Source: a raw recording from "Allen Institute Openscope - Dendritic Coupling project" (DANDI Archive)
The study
The project records GCaMP6f in layer 2/3 or layer 5 pyramidal neurons of awake mice, at two depths at once, to ask whether coupling between apical dendrites and cell bodies depends on how well visual input matches predictions.

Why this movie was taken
It is one excerpt of many recordings, not chosen for its content; this one has regular sequences without violations. Head-fixed male mouse 634402 (Cux2-CreERT2;Camk2a-tTA;Ai93, 133 days), free to run on a wheel; posteromedial visual area; layer 2/3 pyramidal neurons express GCaMP6f (brighter when calcium rises with activity). Left: nominal depth 50 µm, aimed at apical dendrites, may include upper somata. Right: 166 µm, aimed at cell bodies. A bright cell can ghost at the same spot in the other panel. Blank screen 0 to 9.9 s; then, to the end, four 0.3 s Gabor images and a 0.3 s blank, repeating every 1.5 s. Mean running speed is 0 except 2 cm/s in one bin at about 17 to 19 s. 160 frames over 42.55 s, about 0.27 s apart, each averaging 3 raw frames (11.2 Hz), so fast events are blurred. Motion-corrected and denoised by the authors; fixed contrast set separately per panel, gamma 0.7. Scale not recorded; orientation may be rotated or mirrored.

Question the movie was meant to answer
How does calcium signal vary over time in each plane, and does it relate to the other plane, the visual stimulus or running?

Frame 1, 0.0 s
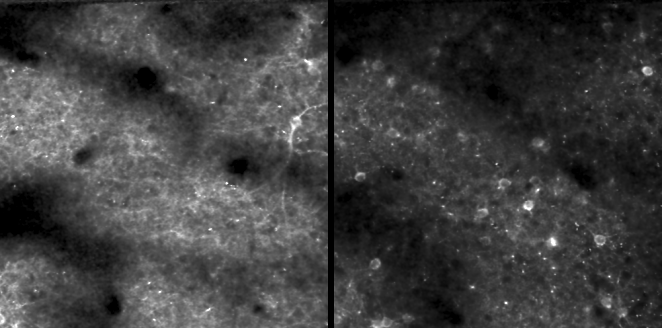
The system is a piece of posteromedial visual cortex in an awake mouse, where layer 2/3 pyramidal neurons receive synaptic input along their dendrites and integrate it at the cell body. Their apical tufts reach into layer 1, which in other work is known to receive feedback and modulatory input, while basal dendrites nearer the soma collect much of the feedforward and local drive. Spikes can propagate back into the dendrites, and dendritic calcium events can in turn promote firing, so comparing the two depths probes that coupling, here during repeated, predictable images.

In the shallow plane, interwoven fine processes form a bright neuropil, and one labelled neuron stands out with a small swollen body, probably a superficial layer 2 soma, giving off thick branching dendrites. Dark round gaps and bands are probably blood vessels and their shadows. In the deeper plane, somata appear as rings because GCaMP6f stays largely out of the nucleus; one compact, filled cell near the centre of the labelled group may be active, or may simply express more indicator or have it in its nucleus.

The screen is blank and the mouse is still, so this is a resting reference. Brightness in one frame mixes calcium with expression level; only changes over time will reveal activity.

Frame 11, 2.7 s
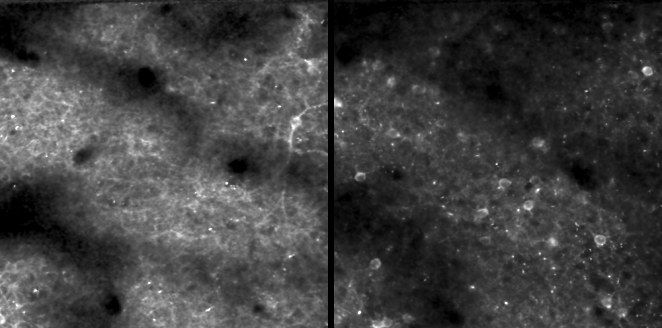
Individual layer 2/3 neurons are firing spontaneously while the screen is blank and the mouse is still. In the deeper plane, one ring-shaped soma in the central group flares by 0.5 s, is already fading at 0.8 s and is back to a dim ring by about 1.9 s. A fast rise and slower fall fits a short burst of spikes: calcium enters through voltage-gated channels, then pumps and buffers clear it while GCaMP6f unbinds. The compact cell nearby, bright at the start, dims over the same second, so it was probably active then rather than simply expressing more indicator. Most neighbouring somata stay steady, so this is sparse firing, not a population-wide event. At 2.7 s another bright structure appears at the plane's edge, probably a cell or process becoming active.

The shallow neuropil barely changes. Its faint spot at 0.5 s lies where the flaring soma sits below, so it is probably ghosting, not dendritic coupling.

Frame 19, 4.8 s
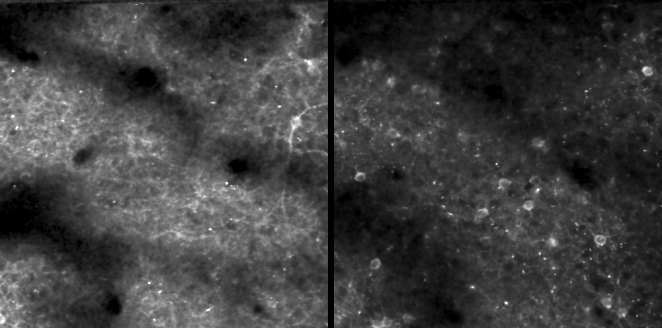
Two layer 2/3 neurons in the deeper plane fire within about half a second of each other, again without any image or running to drive them. The central soma goes from a dim ring at 2.9 s to a bright, filled body by 3.2 s, has clearly faded by 3.7 s and is close to its resting ring by 4.8 s. A second soma, at the plane's margin beside a dark, probably vessel-shadowed area, is barely up at 3.2 s, peaks more modestly at 3.7 s as the first cell fades, and loses almost 90% of that gain by 4.0 s. Each was probably a short spike burst, larger in the first cell. Shared spontaneous input could link them, but one near-coincidence may be chance, and neighbours stay steady.

The shallow neuropil and the superficial neuron do not visibly change, so these bursts have no obvious dendritic counterpart there; weak or out-of-plane signals would be missed.

The structure at the plane's edge is bright at 2.4 and 2.7 s, down to about a fifth of its gain by 2.9 s, and fades on. The processes beside it do not move, and the second soma falls just as fast, so this was probably a brief calcium event in a cell cut by the edge.

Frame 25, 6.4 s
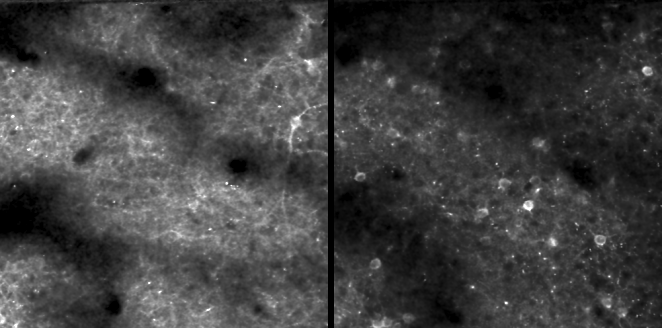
Sparse spontaneous firing continues in the deeper plane, still without images or running, and the compact cell in the central group is active repeatedly. It brightens modestly at 5.1 s, settles by 5.6 s, then flares much more strongly at 6.2 s and has lost most of that gain by 6.4 s. The second event probably reflects more spikes packed into a brief burst, and this repetition supports the earlier reading that its brightness tracks activity, on top of a fairly high resting signal.

A ring-shaped soma nearby starts brightening at 6.2 s and is brighter still at 6.4 s, with its nucleus still dark, so calcium is rising as the compact cell's falls. Their onsets overlap, but the ring cell did not join the 5.1 s event, so any shared drive is not consistent. Other somata hold steady, which argues against a focus shift.

The shallow dendrites and neuropil show no matching change.

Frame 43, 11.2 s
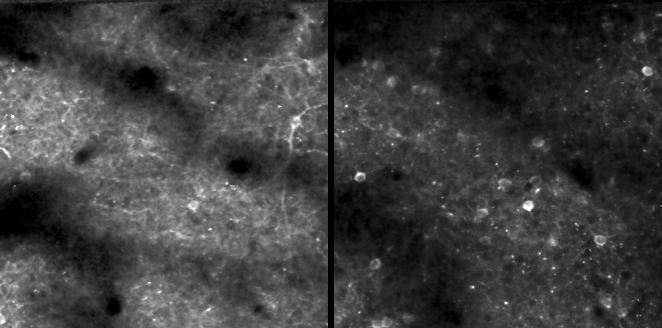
Two layer 2/3 neurons in the deeper plane burst together just as the images begin at 9.9 s, but both are already climbing at 9.6 s, in the last blank frame. The central soma, which was rising at 6.4 s, peaks near 6.7 to 7.0 s, is near rest by 8.6 s, then fills by 9.9 s and stays near saturation to 10.7 s. The marginal soma beside the vessel-shadowed region rises slightly as the central cell peaks, flares at 7.8 s, drops by 8.6 s and flares again at 9.9 to 10.2 s. An onset ahead of the first image argues against visual drive, although frame averaging and denoising blur exact timing. Running cannot explain it, and most neighbours hold steady apart from a small bright body near the central soma that flashes at 8.3 s.

The shallow spots matching these two somata are probably ghosts. A curved process at the shallow plane's margin brightens at 11.0 to 11.2 s, and a patch beside it and a short segment farther in rise slightly with it. That joint rise favours dendritic calcium over edge motion. Neither soma starts a burst then; both are losing calcium. The broader neuropil shows no clear response to the images.

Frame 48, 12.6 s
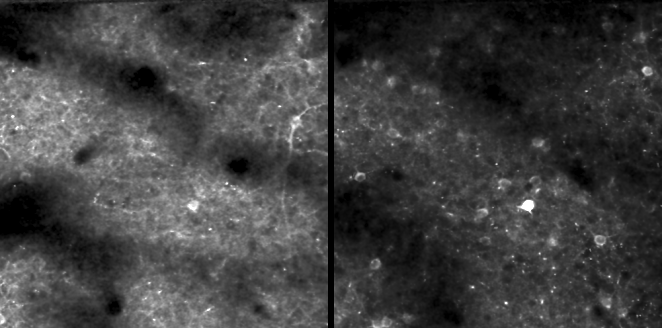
The central soma in the deeper plane fires another strong burst, comparable to the one near 10 s. Its calcium falls from 11.2 s to a near-resting ring by 12.0 s, jumps by 12.3 s and is higher still at 12.6 s, when the whole cell body and short stubs of its proximal dendrites are bright. A rise across two frames suggests sustained spiking or closely spaced bursts, with calcium accumulating faster than pumps clear it. The stubs probably carry calcium from back-propagating spikes, though part of that is extra brightness lifting them into view. Saturation at both peaks hides which burst was larger.

This burst begins about 0.7 to 0.9 s into the image cycle, whereas the previous one began at or just before the first image, so the cell is not clearly locked to one image. The marginal soma beside the vessel shadow keeps fading and does not rejoin, so any drive it shares with the central cell does not act on both every time.

The shallow spot above the bursting soma brightens in step, as a ghost would. The curved shallow process dims by 11.5 s, together with the weaker patch and segment, as a short dendritic transient would.

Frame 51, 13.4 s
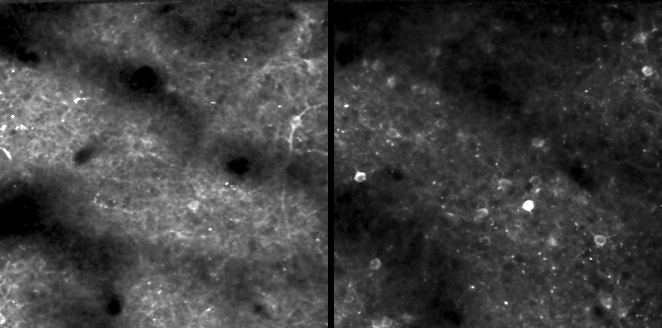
Several apical dendritic segments in the shallow plane switch on together, the clearest dendritic event so far. Between 12.8 and 13.1 s, the curved process at the margin, patches beside it and a short branched segment farther in all brighten, and they stay bright at 13.4 s while the surrounding neuropil holds steady. They are probably branches of one neuron's tuft, filled with calcium by back-propagating spikes or a dendritic spike, as in their weaker joint rise at 11.2 s. A separate short segment elsewhere was already lit at 12.6 to 12.8 s and is fading by 13.1 s, so it is probably another dendrite.

In the deeper plane, the marginal soma starts brightening at 13.1 s and is brighter at 13.4 s, so the segments reach full brightness about one frame before it. They are offset from it and are not its ghost; it could be their parent, but no connection is visible, and at 11.2 s they lit while this soma's calcium was falling. Onset falls about 0.2 s into an image cycle, without running, but one event cannot show visual drive.

The central soma's calcium falls until 13.1 s, then turns up again at 13.4 s, probably from a few more spikes as the marginal cell fires.

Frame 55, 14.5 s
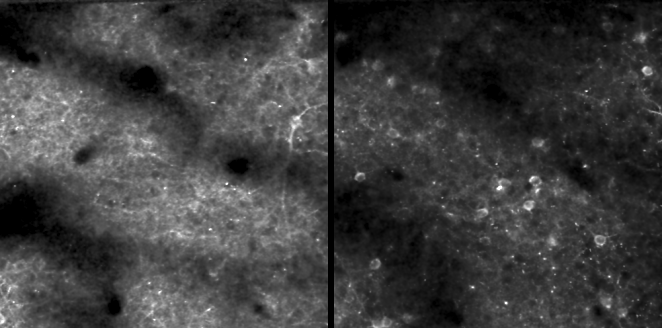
Calcium is clearing from the cells and dendrites that fired last, while other small sets become active. The shallow dendritic segments lose most of their signal by 13.6 s and are almost gone by 13.9 s, whereas the marginal soma is still bright at 13.6 s and nears rest by 14.2 s. Thin branches probably clear faster because of their high surface-to-volume ratio; the overlap fits one neuron but does not prove it. The central soma, topped up at 13.6 s, is nearly a ring by 14.5 s.

Another deep neuron, or dendritic hub, with radiating processes peaks at 13.6 to 13.9 s and has lost most of its gain by 14.5 s. A small bright body against a soma in the central group starts rising at 14.2 s, in the blank, and peaks at 14.5 s together with a neighbouring ring-shaped soma. The earlier start argues against the first image as the trigger for the small body.

At the deeper plane's margin, a dendrite brightens sharply between 13.9 and 14.5 s, probably with calcium from a neuron outside the field, as structures beside it stay in place. A fine process farther in creeps up more slowly; a slight depth shift may add to that, because several inactive somata have dimmed by about a tenth.

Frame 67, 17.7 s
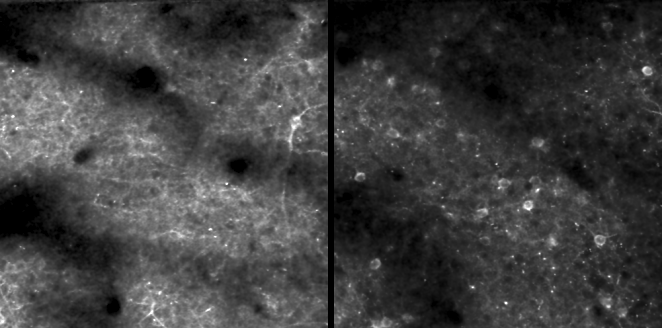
A shallow dendritic arbor becomes active while the deep cells that fired at 14.5 s recover. After a brief flash at 14.2 s, several branches meeting near the lower border of the shallow plane climb slowly from about 15.5 s, stand out as a branched arbor by 16.6 s and are still bright at 17.7 s. The branches rise together and stay up for more than a second, so one neuron is probably sustaining calcium entry through repeated back-propagating or dendritic spikes, although so gradual a climb could include a slight depth shift. No matching soma lights up at that spot below, so ghosting is unlikely; the parent cell body may be out of view. The rise precedes the slight running at about 17 to 19 s, so running probably did not start it.

In the deeper plane, the neighbouring ring cell and small bright body dim by 15.5 s. The central soma brightens again by 17.7 s, near both an image-cycle start and running, so its drive is unclear. The margin dendrite fades, flares for a single frame at 16.6 s and fades again. The soma and bouton next to it do not shift, so this was probably a second brief calcium event in that dendrite rather than edge motion.

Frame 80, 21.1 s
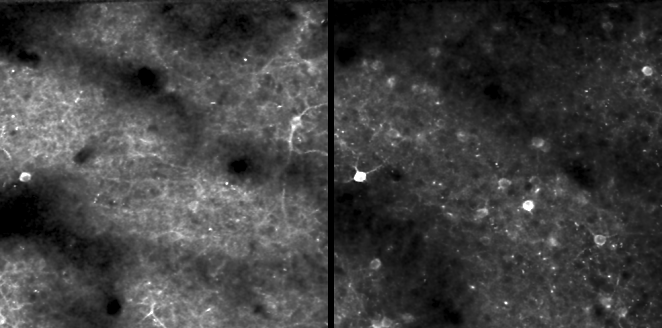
The central and marginal somata fire strong bursts together again, and shallow dendrites light up too. Between 20.6 and 21.1 s, the marginal soma jumps from a dim ring to a saturated body with bright proximal dendrites, while the central soma fills as well. In the shallow plane, the curved marginal process and the short segment farther in brighten by 21.1 s, offset from the marginal soma's obvious ghost. This resembles the pairing at 13.4 s, but here the soma rises a frame before the segments; they may be branches of this neuron, though no link is visible. One fine dendrite was faintly visible from 19.3 s while the soma stayed dim, so a slight depth shift may contribute.

The lower shallow arbor steps up at 17.9 s, peaks near 18.7 s, fades by 20.1 s and rises again at 21.1 s with the other dendrites. The brief running may have boosted its main peak but did not start it. A different soma, beside another vessel shadow, fires separately at 19.3 s. The paired burst follows running by about 2 s, 0.2 to 0.7 s into an image cycle, so neither driver is established.

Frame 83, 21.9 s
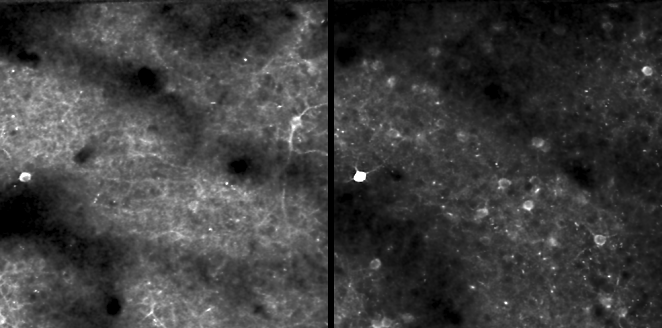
The two paired cells now part ways. The marginal soma in the deeper plane holds its calcium high, while the central soma clears from a filled body at 21.4 s to little more than a ring by 21.9 s. The marginal cell probably took in more calcium during a longer or stronger burst. Its display is saturated and could hide a decline, but its shallow ghost also stays bright.

The shallow curved process and the short segment farther in peak near 21.4 s, dim by 21.7 s and are close to background at 21.9 s, well before the soma recovers. The same order was seen after 13.4 s, so the link to this neuron gains support. Faster clearance in thin branches fits, as does continued somatic spiking that no longer drives the tuft strongly.

The lower shallow arbor is bright again at 21.1 to 21.4 s, then fades, so it is probably active repeatedly. These declines span the last image and the blank, without running, and may be mostly indicator decay rather than a stimulus effect.

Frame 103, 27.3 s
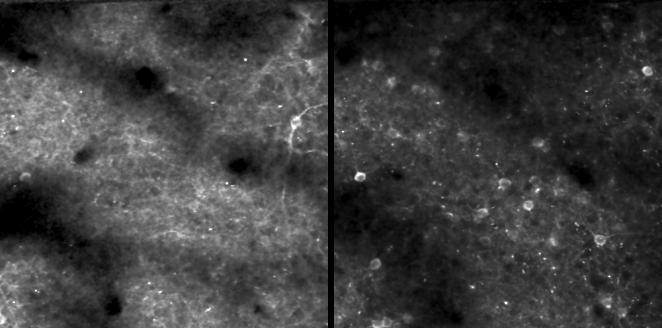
The central and marginal somata burst together twice more, at 23.0 to 23.3 s and at 24.4 to 24.6 s, which makes chance a weaker explanation and shared input more plausible. Both begin rising again by 22.7 to 23.0 s, fill by 23.3 s, clear to bright rings by 24.1 s and fill again within one frame. In each burst their timing agrees to about a frame. The central soma is a resting ring by 25.7 s. The marginal soma clears more slowly and fires once more, modestly and alone, at 26.2 to 26.5 s, so the pairing is not obligatory. Both are edging up at 27.3 s.

The marginal cell's candidate tuft branches do not light up with any of these bursts. The tuft may not have been recruited, or these branches may belong to another cell, so coupling remains uncertain. The lower shallow arbor rises slightly near 23.3 s and then fades to background by about 26 s without a deep counterpart.

The first burst begins about 0.8 to 1.1 s into an image cycle and the second about 0.9 s into the next, without running. Most cycles evoke no such event and the later marginal burst falls elsewhere, so a fixed visual response is unlikely.

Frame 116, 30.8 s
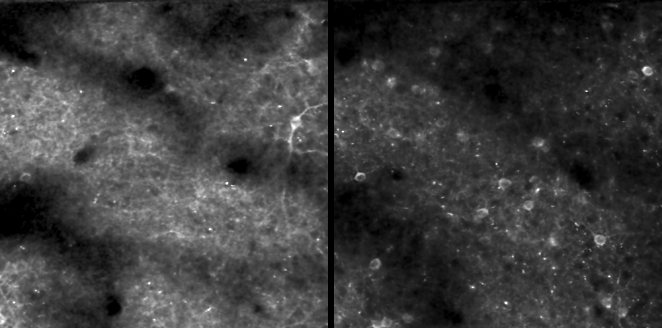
The central and marginal somata become active together yet again, this time to a similar degree, which adds support for shared input. Both are edging up at 27.3 s and clearly bright at 27.6 s. They sag slightly at 27.8 s and rise again at 28.1 s, so each probably fired two closely spaced bursts rather than one. The marginal soma is falling by 28.4 s and is a dimmer ring by 28.9 s. The central soma stays up a little longer and has lost most of its gain by 28.9 s, so the two cells differ mainly in how long they stay active.

The rise begins late in an image cycle, near the fourth image, as the 24.6 s burst did. Yet most other cycles bring no burst at that point, and both cells settle with no new one through the cycle starting at 29.4 s. Fixed visual locking is therefore not supported, and there is no running.

The candidate tuft branches stay dark, so this somatic activity does not recruit them detectably. The superficial soma changes outline slightly without a calcium flare, probably from a small depth shift.

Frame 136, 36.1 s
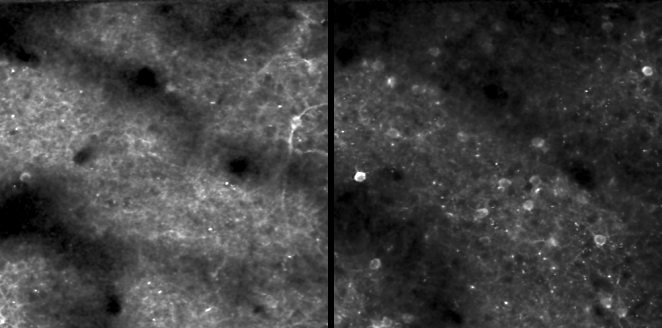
The central and marginal somata activate together once more, but for very different durations, so shared input probably meets different spiking responses in each cell. Both are rings at 30.8 s, rise by 31.0 s and are bright by 31.3 s. The central soma is nearly a ring again at 32.4 s, which fits a brief burst, while the marginal soma climbs further to saturation at 32.1 s, with bright dendritic stubs. It probably keeps firing before its calcium falls through 34.3 s, then it fires again at 35.1 and 35.9 s, this time without the central soma, so their coupling is loose.

The marginal soma's shallow ghost follows it, but its candidate tuft branches stay dark even at 32.1 s. This strong burst weakens the idea that only modest activity fails to recruit them, though brief dendritic signals could be missed. Elsewhere in the shallow plane, a small cluster of bright spots lights from 34.0 to 35.1 s without an obvious deep match, probably local calcium in another dendrite or axon.

The joint rise starts close to the image-cycle start at 30.9 s, without running, but neither soma responds similarly in every cycle, so fixed visual locking remains unsupported.

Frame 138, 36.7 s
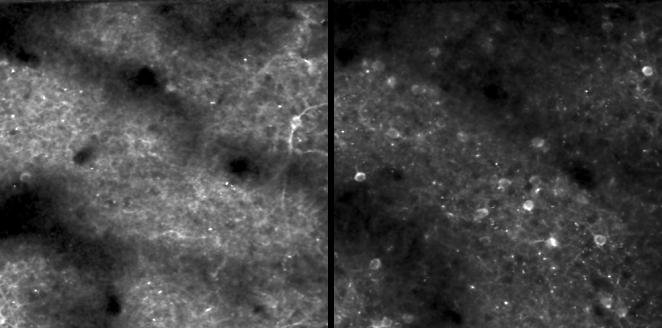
Calcium is clearing from the marginal soma while two cells in the central group of the deeper plane begin a new burst, so activity passes between small sets rather than rising across the population. The marginal soma drops steadily from 36.1 s to a bright ring by 36.7 s, which suggests its latest burst was brief. By 36.7 s, a compact central cell flares with a thin proximal dendrite, probably loaded by back-propagating spikes, and the central soma followed earlier brightens more modestly. A bright point far from both also rises in the same frame.

In the shallow plane, a fine, roughly horizontal process is already visible at 36.4 s and brightens slightly as the compact cell fires. It lies on the side toward which that cell's dendrite points and extends beyond the cell's likely ghost, so it could be one of its dendrites, although the change is small and no connection is visible.

The onset falls near the end of the fourth image or in the blank, without running; one event cannot establish visual drive.

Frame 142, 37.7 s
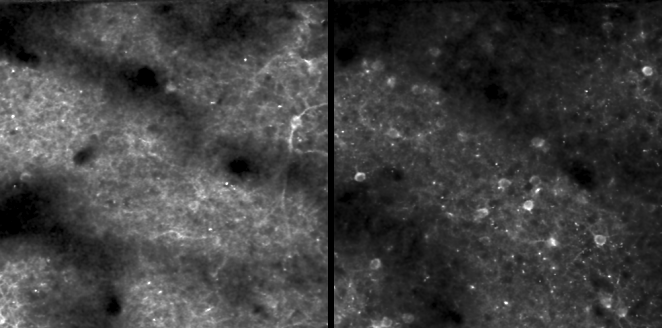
The compact central cell finishes a brief, strong burst, and calcium extrusion and indicator unbinding now dominate. Its soma, in the deeper plane, peaks at 36.9 s as a filled, saturated body, shrinks to a bright core by 37.2 s and is much dimmer by 37.7 s. Its thin proximal dendrite brightens with it and fades to a trace, which fits calcium loading by back-propagating spikes. The rise precedes the image cycle starting at 36.9 s and the signal falls through its first images, so that sequence did not trigger the burst.

The ring-shaped neighbour dims by 36.9 s and recovers slightly at 37.7 s, so it does not follow the compact cell. A small bright body against another soma rises at 37.2 to 37.5 s, then fades, probably a separate local event.

The fine shallow process stays visible while the compact cell dims, weakening my suggestion that it carries this cell's burst; it may be a steadily labelled dendrite.

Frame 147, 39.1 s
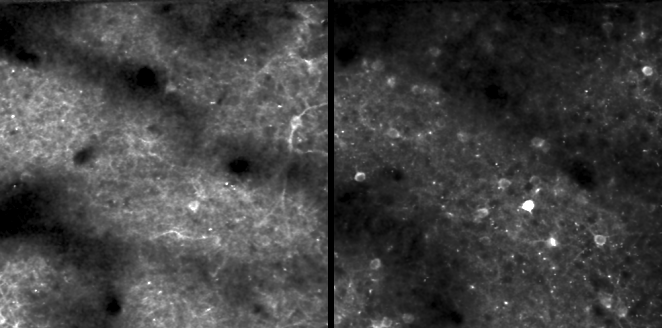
The marginal and central somata in the deeper plane fire one after the other, so this time the pair is offset by about half a second rather than synchronous. The marginal soma, beside the vessel-shadowed region, flares by 38.0 s, holds to 38.3 s and then settles to a ring by 39.1 s. The central soma fires as that one clears: it is up at 38.5 s, then saturated with short dendritic stubs at 38.8 and 39.1 s, as in its earlier strong bursts. A loose shared drive could produce such an order, as could independent firing. Each cell's spot in the shallow plane follows it and is probably a ghost. A small spot under a distant ring-shaped soma flashes at 38.5 s while that soma stays steady, so it is probably a dendrite or bouton.

The compact cell regains calcium more modestly from about 38.5 s. The fine shallow process brightens clearly only at 39.1 s, after both cells have risen. It is therefore not just steadily labelled, as I suggested, but this timing does not show which cell it belongs to.

The first burst starts late in one image cycle and the second within about 0.4 s of the next, without running, so no consistent visual locking appears.

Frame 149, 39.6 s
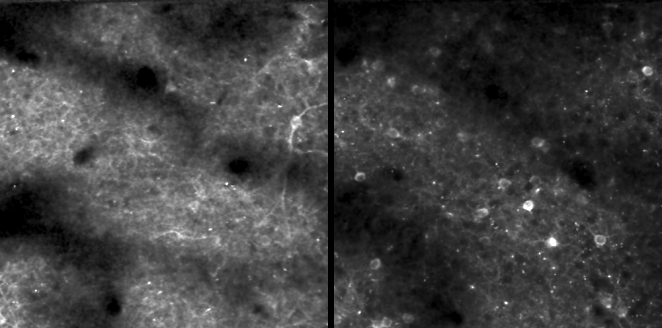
Calcium is clearing from the central soma in the deeper plane while the compact cell stays active, so the two neighbours separate again. The central soma is saturated at 39.1 s, slightly smaller at 39.3 s, and by 39.6 s shows a dimmer centre inside a still bright ring, with its dendritic stubs fading. Its firing has probably stopped or slowed, letting extrusion and indicator unbinding dominate. The compact cell holds its signal and looks slightly fuller at 39.6 s, which suggests continued or renewed spiking.

The fine shallow process reaches its peak at 39.3 s and drops sharply by 39.6 s. At its peak the central soma is already losing calcium, and the process falls while the compact cell is still rising. It follows neither soma closely, so either could be its parent, or a third cell out of view.

The decline spans the third and fourth images without running, and the surrounding neuropil shows no clear response.

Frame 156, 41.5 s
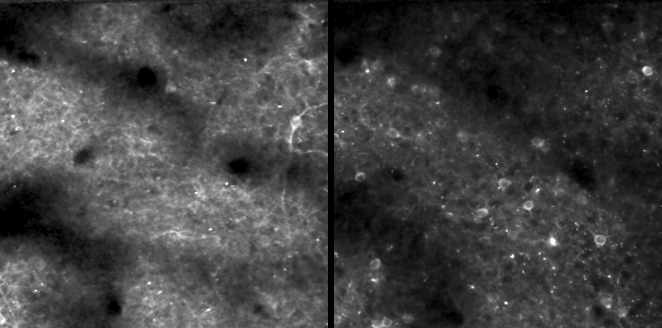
The central soma completes its recovery while small, separate structures switch on around it, so the network stays sparsely active rather than going quiet. In the deeper plane, this soma falls from a bright ring at 39.6 s to near its resting ring by 40.1 s and stays there, about a second after saturating, with no sign of a new burst.

The compact cell loses calcium more gradually, is lowest around 40.7 to 40.9 s, then flares again at 41.2 to 41.5 s, probably from a few more spikes. The fine shallow process fades to 40.7 s and then brightens slightly with that flare while the central soma stays at rest. This small joint rise favours the compact cell over the central soma as parent, though a third cell remains possible.

Small bright points appear far from the central group at 41.2 s, then beside the compact cell and under a distant ring-shaped soma at 41.5 s, the last at the spot that flashed at 38.5 s. They are probably dendrites cut across or axonal boutons with local calcium entry. The 41.2 s changes fall in the blank and the others right at the next image's start, without running, so visual drive remains unsupported.

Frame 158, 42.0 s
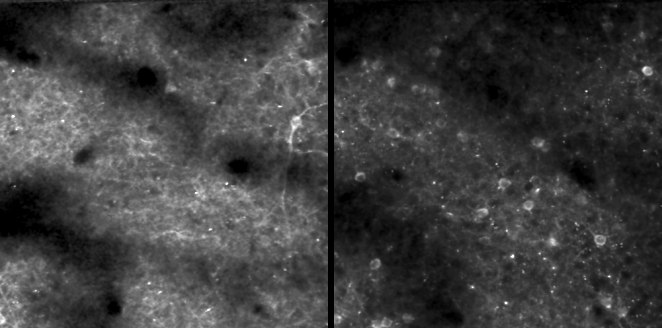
Calcium is clearing from most of the small structures that switched on at 41.2 to 41.5 s, and no soma starts a new burst, so the network briefly returns to a near-resting pattern. The compact cell loses much of its latest gain by 41.7 s and fades further by 42.0 s. The spot beneath the distant ring-shaped soma fades over the same two frames and is then gone. That soma's own ring stays steady throughout, so the spot was probably not part of a burst in that cell. The same spot had flashed at 38.5 s with its surroundings in place, so a local event in a passing dendrite or bouton fits better than motion. The bright point beside the compact cell behaves differently: it dims at 41.7 s and flashes again at 42.0 s, probably a bouton or thin dendrite with repeated, very brief calcium entry.

The superficial neuron and shallow neuropil hold steady. The decline runs through the first two images of a cycle without running, so these images evoke no visible population response and no clear dendritic counterpart.

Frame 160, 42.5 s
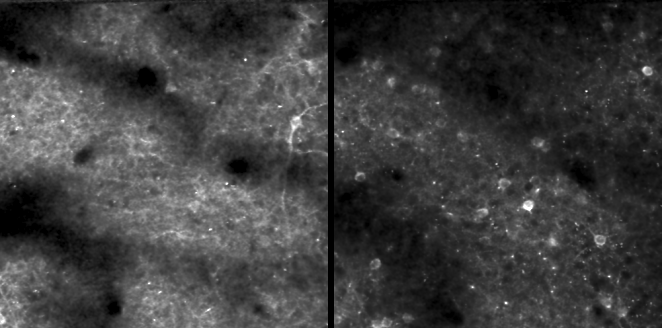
The central soma in the deeper plane, the one followed throughout, starts another burst, ending the brief quiet. It is still a resting ring at 42.3 s, but by 42.5 s its cytoplasm is very bright, and so is a short stub of proximal dendrite. A rise this large within one frame interval fits several closely spaced spikes admitting calcium faster than it can be cleared. The nuclear region stays somewhat dimmer, as expected early in a transient. Neighbouring somata hold steady, so neither a focus shift nor a population event explains it.

The fine shallow process does not brighten, which fits the view that this soma is not its parent, although the movie ends too soon to rule out a delayed response. The marginal soma stays at rest, so this burst is not shared.

The onset falls around the fourth image, without running. This cell's earlier bursts began at various points in the cycle and also during the blank screen, so its firing still looks intermittent rather than locked to the images.

